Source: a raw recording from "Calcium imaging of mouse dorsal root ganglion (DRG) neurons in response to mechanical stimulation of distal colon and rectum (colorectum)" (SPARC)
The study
The authors removed mouse colorectum with its spinal nerves and T12 to S1 DRGs, kept them connected in warm Krebs solution, and imaged whole ganglia while distending the colorectum, running fluid along its lining, or perfusing chemicals. The aim was to characterise colorectal afferents and map where their cell bodies lie.

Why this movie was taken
It is one of many recordings across animals, ganglia and stimuli, not chosen for what it shows. It films a live ex vivo T12 DRG from a male mouse (20.8 weeks, zymosan group). VGLUT2 sensory neurons express GCaMP6f, brighter when calcium rises; few serve the colon. The file name indicates mucosal shear; onset times are not recorded. Top: widefield fluorescence, reduced in size. Bottom: same field, aligned, showing each spot's rise over its baseline relative to its surroundings (black none, white 6%), lightly smoothed. It hides field-wide changes; focus shifts, movement or debris can light it up, and rings or crescents during shifts are probably dust. 175 frames, 0 to 34.8 s (about 0.2 s apart), one in 12 kept, so brief events can be missed. Scale unknown; the record's pixel size and frame rate do not fit this file.

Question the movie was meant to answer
Does calcium change in any neurons of this ganglion during the recording with mucosal shear, and if so where and when?

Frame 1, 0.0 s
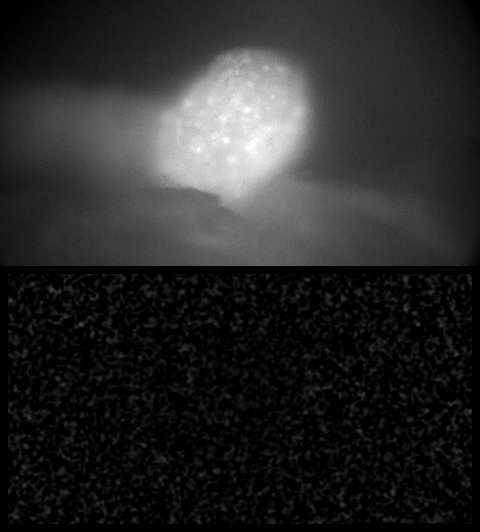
This T12 dorsal root ganglion holds the cell bodies of sensory neurons, packed into a compact oval and seen here as many small bright somata above a diffuse glow from cells deeper in the tissue. The paler band leaving one side is probably its nerve or root, out of focus. Each neuron is pseudounipolar: one axon splits, with one branch running to the periphery and the other to the spinal cord. Spikes starting in the colorectal wall can invade the soma and open voltage-gated calcium channels, and the calcium that enters brightens GCaMP6f within a fraction of a second. In other work, thoracolumbar ganglia such as T12 supply the colon by the splanchnic route, but only through a small minority of their neurons, and colonic zymosan can sensitise such afferents. Shear along the mucosa therefore tests whether a few scattered cells fire, not the whole ganglion.

No neuron stands out as active now. The relative-change map shows only faint mottling, no stronger over the ganglion than over the empty bath, which fits noise. The brightest somata may simply express more sensor, hold more resting calcium or lie in focus, so their brightness is not evidence of firing. Whether shear has begun is unknown.

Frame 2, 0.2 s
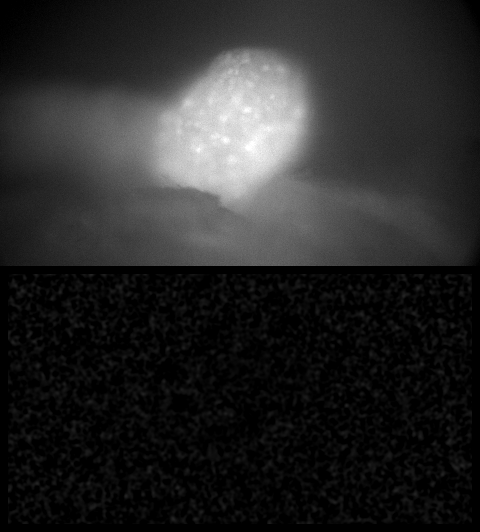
The ganglion's neurons stay quiet over this fifth of a second: no soma brightens against its neighbours, and the same cells remain the brightest in the raw image. The faint mottling in the relative-change map has reshuffled rather than persisted at any cell, and it is no stronger over the ganglion than over the bath, which supports the earlier reading of it as noise.

A burst of spikes invading a soma should lift GCaMP6f within this interval and leave it raised for several frames, because calcium is cleared from the cell body more slowly than it enters. No cell shows even the start of such a rise. In faster whole-ganglion GCaMP6f recordings, single spikes in a soma could be resolved at rates up to about 4 per second (PMC6513768). Here, with sparser frames, smoothing and widefield glow, a lone spike could still be missed, especially in a cell below the focal plane. The silence says little about the colonic afferents' sensitivity, as shear may not have started.

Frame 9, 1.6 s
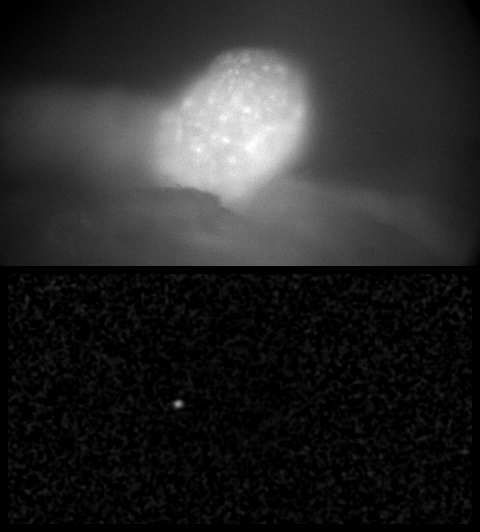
One neuron near the ganglion's nerve-side margin now appears to be firing. Its GCaMP6f signal is barely above noise at 1.2 s, clear at 1.4 s and stronger again at 1.6 s, reaching roughly 4% over baseline. The rise stays in one compact, soma-sized spot while every other cell remains at noise level. A focus shift or tissue movement should have disturbed several bright somata together, so a calcium rise in one cell is the better reading.

The stepwise climb suggests calcium entering faster than pumps and buffers remove it, probably because a train of spikes is repeatedly opening the soma's voltage-gated channels. The true change in the cell is probably larger, since glow from out-of-focus tissue inflates the baseline.

One isolated responder fits the sparse colonic supply, but it could equally be a spontaneously active neuron or one serving another target. Without a stimulus time, shear cannot be named as the cause.

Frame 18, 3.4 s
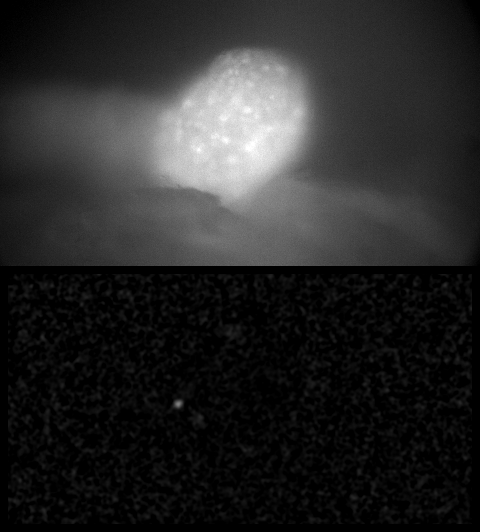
The neuron near the nerve-side margin has passed its calcium peak but has not returned to rest. Its GCaMP6f signal tops out near 5% at 1.8 s, drops quickly to just under 3% by 2.4 s, sags to about 2.4% near 3.0 to 3.2 s and turns up again to about 3% at 3.4 s. Influx probably slowed after an initial burst, letting pumps and buffers gain ground. The lingering elevation could mean continued slower firing or simply slow calcium clearance; the upturn at 3.4 s would suit a few fresh spikes but is still small.

Two weaker signals may mark other neurons. A diffuse patch among the small somata at the ganglion's far end is present from 2.0 s and strongest near 2.6 to 2.8 s. Another, beside the first responder, is barely visible from about 2.4 s and clearest at 3.2 to 3.4 s. Both are only about 1%, but they persist in place, unlike the noise. Their blur would suit active cells below the focal plane, and the tissue hardly moves here, so movement is a less likely cause. Staggered onsets would argue against one synchronous volley, but do not identify shear as the cause.

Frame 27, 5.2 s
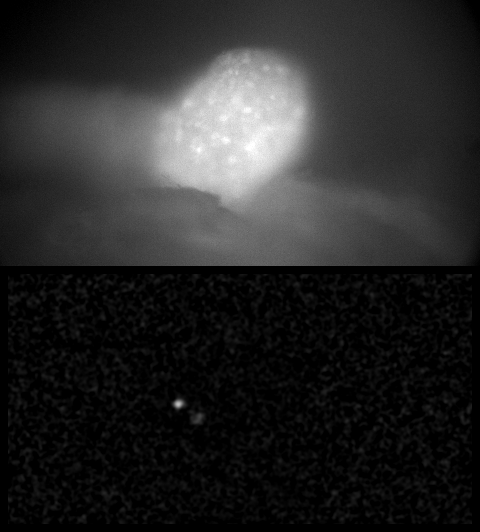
The first neuron has fired again, probably twice, and a neighbour now joins it as a probable second responder. The first cell's GCaMP6f signal rises a little to just over 3% at 3.6 to 3.8 s, falls to roughly 1.7% at 4.4 to 4.6 s, then climbs through 4.8 s to about 4.5% at 5.2 s. That fairly quick fall suggests its earlier plateau reflected continued slower firing more than slow clearance. The rebound implies fresh calcium entry, probably from another spike burst.

The neighbour strengthens to about 1.5% by 4.4 to 4.6 s, just as the first cell dims, and holds near that level. These opposite changes argue against a shared focus shift and against glow spreading from the first cell. Its broader, blurred outline suits a larger or deeper soma. The far-end patch weakens toward noise but does not quite vanish, so it remains doubtful.

Separate time courses suggest independently firing afferents, but whether shear drives either is still unknown.

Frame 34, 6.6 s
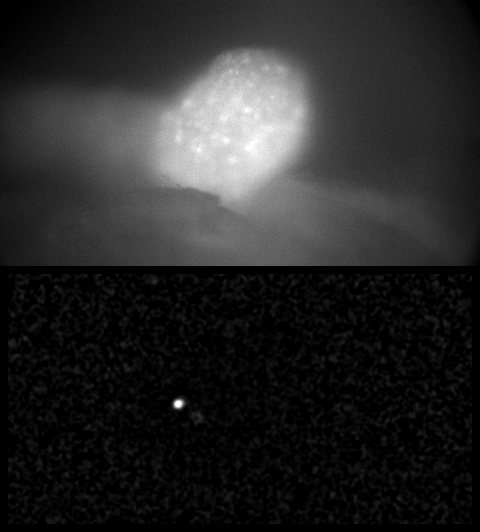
The first neuron fires another, stronger burst before it has cleared the calcium from the last one. Its GCaMP6f signal eases from about 4.5% at 5.2 s to about 3.6% at 5.6 s, climbs again by 6.0 s, and from 6.2 s reaches the map's 6% ceiling. In the unclipped fluorescence the soma goes on rising, to about 7.5% over its surroundings by 6.6 s. Calcium from new spikes probably adds to what remained, so the greater height need not mean a proportionally higher firing rate. The other bright somata stay at noise level, which argues against a focus shift.

The neighbour does not share this burst: it holds near 1.5% until about 6.0 s, then fades toward 1%. Its influx has probably slowed, though the map's comparison with surroundings could exaggerate the dimming beside so bright a cell. The doubtful far-end patch flickers up once more around 5.4 to 5.8 s, to under 1%, which would suit weak firing in a deeper cell.

The repeated bursts could reflect sustained or fluctuating drive at a peripheral ending, or spontaneous bursting; shear remains unproven.

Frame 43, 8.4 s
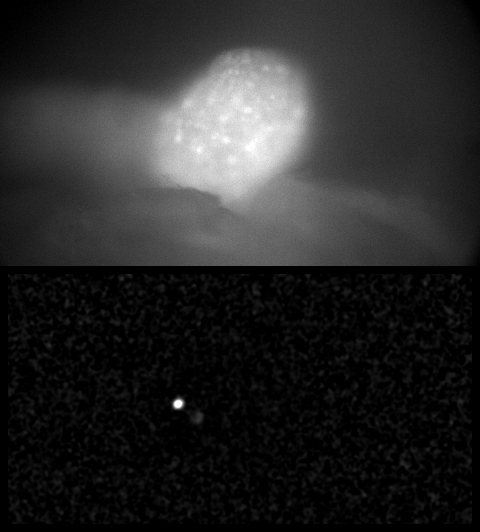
The first neuron keeps loading calcium, then holds it high instead of letting it fall between bursts. Its GCaMP6f signal sits at the map's 6% ceiling from 6.6 to 8.4 s, but the spot's saturated core widens until about 7.4 s. The unclipped fluorescence climbs from about 7.5% over the soma's surroundings at 6.6 s to about 9% by 7.8 s, then levels off. After its first peak this cell lost much of its signal within about 0.4 s, so this climb and plateau probably need continuing spikes to keep calcium entry level with or ahead of removal. In faster GCaMP6f recordings from sensory ganglia, spikes at about 8 per second already merge into one raised signal (PMC6513768), so a smooth plateau can hide a regular spike train. Slower clearance at a high calcium load could contribute.

The neighbour recovers modestly, from below 1% to a little over 1% by 7.6 to 8.4 s, probably through renewed weak firing. Because it brightens while the first cell stays bright, its earlier dimming is less likely to be only an effect of the map's comparison with surroundings.

No other neuron convincingly joins in. Such sparse, lasting activity would suit sustained drive to one or two afferents, but spontaneous firing remains possible.

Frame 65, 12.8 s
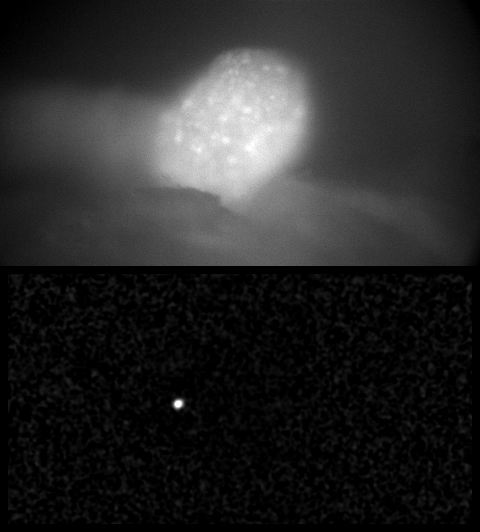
Both neurons reach the end of their strongest activity: the first begins to let its calcium slip from a high plateau, while its neighbour fades almost to baseline. The first cell's GCaMP6f signal remains at the map's 6% ceiling, but the unclipped fluorescence holds near 9% over its surroundings only until about 10.5 s. It then eases to a little over 8% by about 12 s and under 8% by 12.8 s, as the saturated core narrows. Because this cell shed calcium quickly after its earlier bursts, ongoing spikes remain the likeliest support for the plateau. Slow release of calcium taken up by mitochondria during heavy firing could also prolong it.

The neighbour climbs back almost to its earlier height, just under 1.5%, at about 9.0 s, so it probably fired a second bout. It weakens from about 10 s and is close to noise by 12.4 to 12.8 s. This slow fade suggests its firing has thinned or stopped, letting pumps clear the remaining calcium. With the somata as sharp as before, the fade is unlikely to be a shift in focus.

The two declines start within about a second of each other, which would suit a shared drive weakening, though unrelated drives that happened to wane together would look the same. No further neuron is convincingly recruited.

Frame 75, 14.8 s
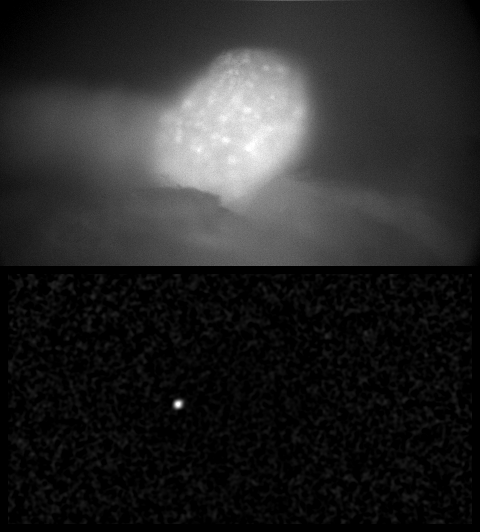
The first neuron goes on losing calcium, now faster than at the start of its decline, while its neighbour stays near baseline and no other cell joins in. The unclipped fluorescence falls from just under 8% over the soma's surroundings at 12.8 s to just under 6% by 14.8 s. The GCaMP6f map shows this as a shrinking saturated core, until by 14.8 s only the centre is near the 6% ceiling.

Removal has probably outpaced entry as spikes become less frequent, through adaptation of the ending, weakening drive or a waning spontaneous burst. The decline is much slower than the drop after the first peak, so firing may be thinning rather than stopping; mitochondria releasing stored calcium could also slow the fall. The other somata keep their sharpness and position, so the dimming belongs to this cell and not to a change of focus.

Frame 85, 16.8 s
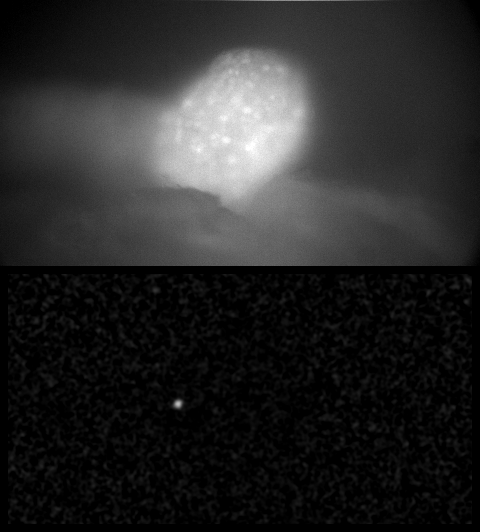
The first neuron keeps losing calcium, slowly and without any new burst, while its neighbour stays at baseline and no other cell is recruited. Its GCaMP6f signal falls from near the map's 6% ceiling at 14.8 s to about 4.5% at 16.8 s, with no clear rebound on the way. The other somata stay steady and equally sharp, so the decline is a real fall in this cell's calcium.

The cell loses about 1.5% over 2 s, whereas it shed about 2% in 0.4 s after its first peak. Sparser spikes may still be admitting some calcium, or mitochondria may be unloading what they took up during the plateau. In other sensory neurons, a sustained shoulder as calcium falls is read as a sign of mitochondrial buffering (PMC3481352). The quick early drop may also have been helped by calcium spreading inward from the membrane and by empty stores, so slow recovery after a long load does not require continued firing. A smooth slope without the earlier dips and rebounds suits mitochondrial release or evenly thinning firing, and cannot separate them. Whether shear has ended, or the ending is adapting, remains unknown.

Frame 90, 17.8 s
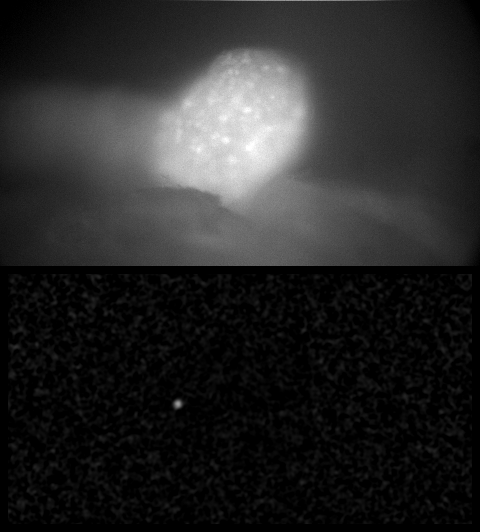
The first neuron goes on losing calcium at much the same slow pace, and neither it nor its silent neighbour starts a new burst. Its GCaMP6f signal slips from about 4.5% to a little over 3.5% between 16.8 and 17.8 s, in small steps without a rebound like the one that began near 4.8 s. The other somata stay at noise level and keep their sharpness, so the fall belongs to this cell.

The absence of rebounds makes renewed strong bursting unlikely, though sparse spikes could still slow the fall. Nothing in this second separates thinning firing from stored calcium returning to the cytoplasm.

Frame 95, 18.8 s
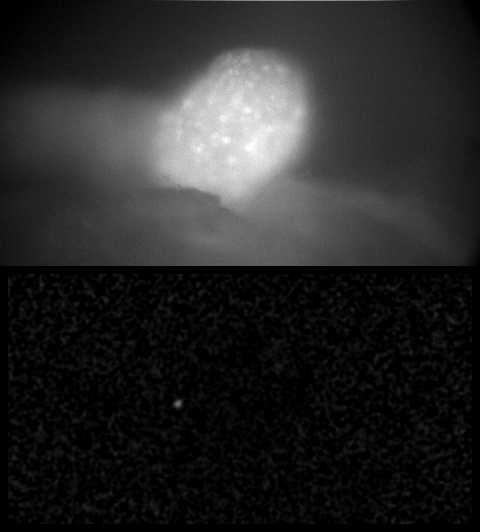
The first neuron is still clearing calcium at about the same pace, and no new burst interrupts the fall. Its GCaMP6f signal slips from a little over 3.5% at 17.8 s to a little over 2.5% by 18.8 s, without a clear rebound, while its neighbour remains at noise level. The loss over each second since 14.8 s has varied between about 0.6 and 1.1%, and this second lies within that range, so there is no sign of speeding up. Simple clearance toward rest should slow as calcium drops, and so far it has not clearly done so. That would suit a source sustaining the calcium, either sparse firing or mitochondrial release, that is itself fading.

A very faint, diffuse patch appears at the ganglion's far end around 18.2 to 18.8 s, well to one side of the doubtful early one, so it is not a repeat of it. It is below 0.5% and hardly above noise; weak activity in a deeper cell is possible, but it is not convincing recruitment. Whether shear has stopped remains unknown.

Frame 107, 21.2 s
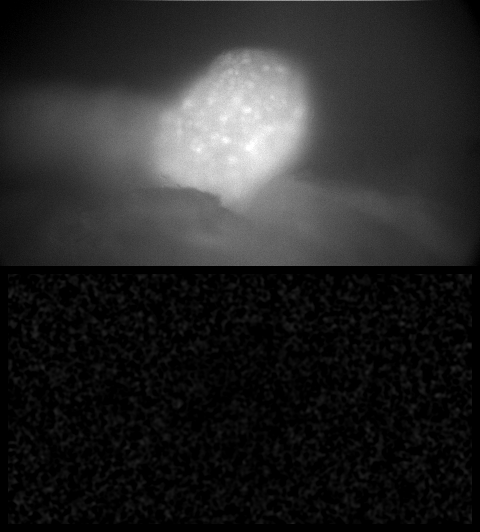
The first neuron has now cleared nearly all the extra calcium it gained, at the close of an active episode of about 20 s. Its GCaMP6f signal falls from a little over 2.5% at 18.8 s to just under 2% at 20.0 s and is barely above noise by 21.2 s, with no rebound. The other somata stay sharp and steady, so the fall is a real return toward rest. The neighbour stays silent, and the faint far-end patch does not persist.

The cell has lost a little under 1% per second for most of the time since 14.8 s, easing only as it nears baseline. A near-straight decline could mean that firing or mitochondrial release is fading. It could also come from the sensor, because GCaMP6f responds steeply to calcium and underreports low levels, so calcium may still sit slightly above rest. Strong firing has probably stopped, but whether shear ended or the afferent adapted is unknown.

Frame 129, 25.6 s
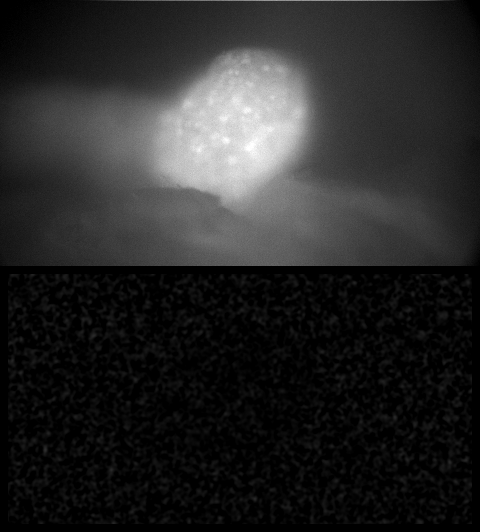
The first neuron loses its last extra calcium, and a different cell, deeper in the body of the ganglion and away from that neuron, probably fires a brief bout. The new site's GCaMP6f signal emerges at about 21.4 s, pauses near 22.0 s, climbs to roughly 1% by 22.8 to 23.0 s, has about halved by 23.8 s and is lost by 25.0 s. A rise in two steps followed by a slower fade, confined to about one soma, suits a short train of spikes and then clearance. Its broad, blurred outline resembles the neighbour's and would suit a soma below the focal plane. The tissue hardly moves at this time, which makes movement a poor explanation, but the signal is small, so the cell remains a tentative responder.

The first neuron's signal lingers just above noise until about 22.4 s and is gone by 23.4 s. Its final decay therefore overlaps the start of the new event, but one cell falls while the other rises, which argues against a shared volley. Whether either served the colon, or answered shear, remains unknown.

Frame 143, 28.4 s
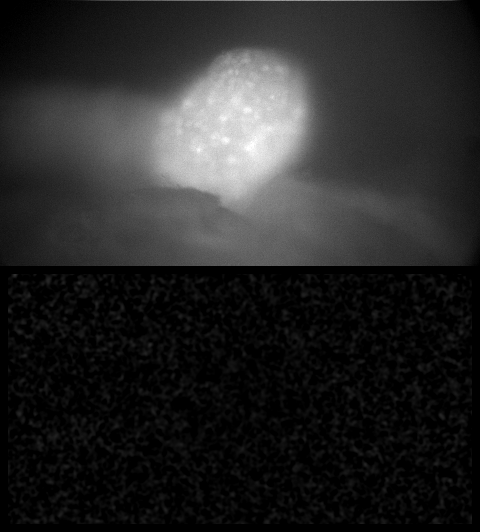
The ganglion has gone quiet: none of the three neurons that were active or possibly active earlier fires detectably again, and no new cell joins them. From 25.6 to 28.4 s the relative-change map holds only shifting mottling, fainter over the ganglion than over the bath. Even a rise of about 1% confined to one soma should therefore show here, although single spikes or deep cells could still be missed.

The first neuron has now stayed at baseline for about 5 s, longer than the gaps of a few seconds or less between the starts of its early bursts. That makes a pause between bursts less likely and suggests its drive has ended, its ending has adapted, or it remains less excitable after heavy firing. The tentative deeper cell does not repeat its brief event in this interval, so its identity as a neuron gains no support yet. Without a stimulus time, this quiet cannot be matched to the end of shear.

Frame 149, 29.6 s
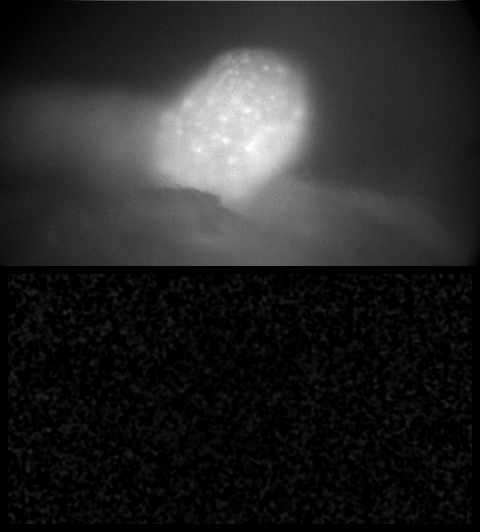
The ganglion stays quiet for another 1.2 s: neither the first neuron, its neighbour nor the tentative deeper cell raises its calcium again, and no new soma joins them. The GCaMP6f map shows only mottling that reshuffles from moment to moment, no stronger over the ganglion than over the bath, and the same somata remain the brightest in the raw image. The whole field, empty bath included, dims slightly at about 28.4 to 28.6 s, so that step comes from the light or camera and not from a fall in calcium.

The first neuron has now been at baseline for more than 6 s, so a return to its early rhythm of repeated bursts looks less likely still. Most of these neurons evidently have little ongoing firing that this method can detect, which is usual for sensory neurons without a stimulus at their endings; mucosal colorectal afferents, for example, are generally silent at rest (PMC6288476). That background makes the first cell's long episode stand out, but does not show what drove it: shear that has since stopped, an ending that has adapted, or a spontaneous bout that has run its course would all leave the same silence.

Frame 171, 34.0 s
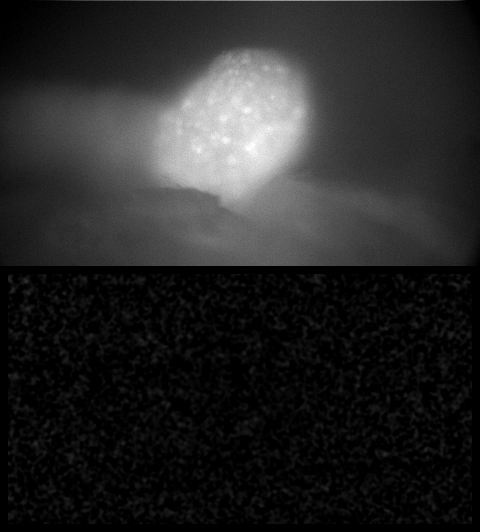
Most of the ganglion stays quiet, but the tentative deeper cell may be starting to raise its calcium again. Its GCaMP6f signal flickers just above noise at about 32.8 to 33.0 s, drops back, then creeps up from 33.6 s to roughly 0.35% at 34.0 s, in the place where it rose near 22.8 s. This is too small to call a burst, though a few spikes in a cell below the focal plane would look like this.

The first neuron has now been silent for about 11 s. Its site is slightly darker in the relative-change map than the mottling around it, as it also was just before its first rise, so the dip probably reflects a baseline set while the cell was active for much of the recording. It does not show that calcium fell below rest.

Calcium therefore changed clearly in one neuron near the nerve-side margin, from about 1 to 22 s, and probably in its neighbour until about 12.5 s. The deeper cell remains a tentative third. In other work only 1 to 2% of ganglion neurons project to the distal colon (PMC4602093), so a handful of scattered responders is plausible for colonic afferents. Here, without a stimulus time, shear remains a possible driver rather than a demonstrated one.

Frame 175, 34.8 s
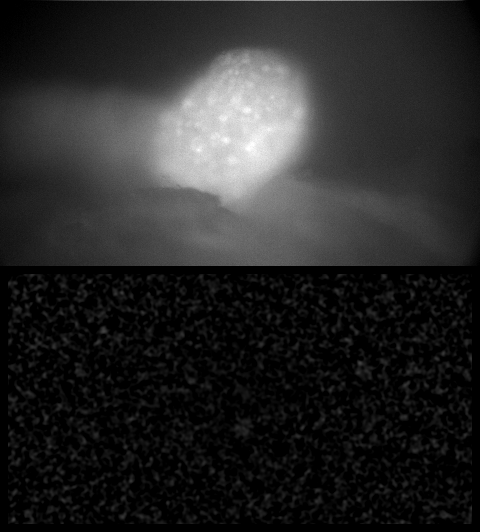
The ganglion ends the recording with the deeper cell probably firing for a second time. Its diffuse GCaMP6f signal, near one of the brightest somata, lies where the brief bout peaked at about 22.8 s. It holds at about 0.4% from 34.2 to 34.6 s and is stronger still, roughly 0.6%, at 34.8 s. A second rise in the same soma-sized place, without tissue movement, makes drifting debris or a focus shift less likely and a neuron below the focal plane more likely. The movie stops before a peak or decay could confirm a spike train. The stronger mottling at 34.8 s extends across the empty bath, so it is noise rather than recruitment.

The first neuron and its neighbour do not resume firing. The answer is therefore that calcium rose clearly in one neuron, probably in its neighbour, and probably in the deeper cell on two occasions. Linking any of them to mucosal shear would need the stimulus time, and linking them to the colon would need tracing or repeated responses.

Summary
This T12 ganglion houses sensory cell bodies whose peripheral axons carry spikes from their targets. Spikes invading a soma open calcium channels, and GCaMP6f reports the calcium that enters. Most neurons stayed quiet, but one near the nerve-side margin began brightening at about 1 s. It peaked near 5% at 1.8 s, fell, rose slightly at 3.6 to 3.8 s, rebounded from about 4.8 s, and passed the map's 6% ceiling at 6.2 s. Unclipped fluorescence shows it climbing to about 9% by 7.8 s, holding until about 10.5 s, then declining almost steadily to near baseline by 21 to 22 s. The early rebounds imply repeated spike bursts. The plateau probably reflects continued firing, and the slow fall could reflect thinning firing, mitochondrial calcium release or both. A neighbour rose weakly from about 2.5 to 3 s, reached about 1.5% by 4.4 s, dipped near 7 s, recovered by 9 s and neared noise by about 12.5 s, on its own time course. A deeper, blurred cell rose to about 1% between 21.4 and 25 s, and the same place rose again from about 34 s to the end. The two main cells did not resume activity.

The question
Yes, calcium changed, but the movie only partly answers the question. One neuron near the nerve-side margin rose clearly from about 1 to 22 s. Its neighbour, deeper into the ganglion, probably rose from about 3 to 12.5 s. A third cell in the body of the ganglion probably rose near 22.8 s and again at the end. The frame at 5.2 s shows the first two, that at 16.8 s only the first, and those at 0.0 and 25.6 s none. A patch at the far end from 2 to about 6 s is weaker, but in another shear recording of this ganglion, focused differently, the same place brightens again, so it may be a cell below this focal plane. The faint patch near 18.5 s is doubtful. In a recording of the same field labelled as probable distension, the neighbour is active twice while the first cell stays at noise. That makes the neighbour more secure as a neuron. It would also fit a first cell that answers shear but not stretch, as mucosal afferents do (PMC6513768), but one recording of each cannot show it. Without a stimulus time, repeat trial or no-shear control, shear cannot be named as the cause, nor can any neuron be identified as colonic. Field-wide changes and single spikes could also be missed.

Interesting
First, the first neuron moved from separate bursts to a sustained plateau about twice as high as its first peak. This could mean growing drive at its ending, or calcium accumulating as bursts came closer together. I am confident of the change in pattern, not its cause. Mucosal afferents typically answer light stroking with a brief burst (PMC6288476), so a 20 s episode would need lasting drive, sensitisation or spontaneous firing. Faster imaging with simultaneous recording from its axon could separate these.

Second, its calcium fell far more slowly after the plateau than after the first peak. Mitochondria may have unloaded stored calcium, as a shoulder in the decay suggests in other sensory neurons (PMC3481352), or firing may have thinned. The difference is clear, the mechanism uncertain. Blocking mitochondrial calcium release after an electrically fixed spike train would test it.

Third, the second responder lay close to the first, began about 2 s later and started its final decline at about the same time. In other work, colonic inflammation increases gap-junction coupling between the satellite glia around different ganglion neurons and makes colonic neurons more excitable (PMC4602093), so an interaction through glia is possible. However, the separate early time courses, and the neighbour's activity without the first cell in the companion recording, make chance or a shared target at least as plausible; confidence is low. Repeated trials with a gap-junction blocker applied only to the ganglion, and comparison with uninflamed mice, would test this.

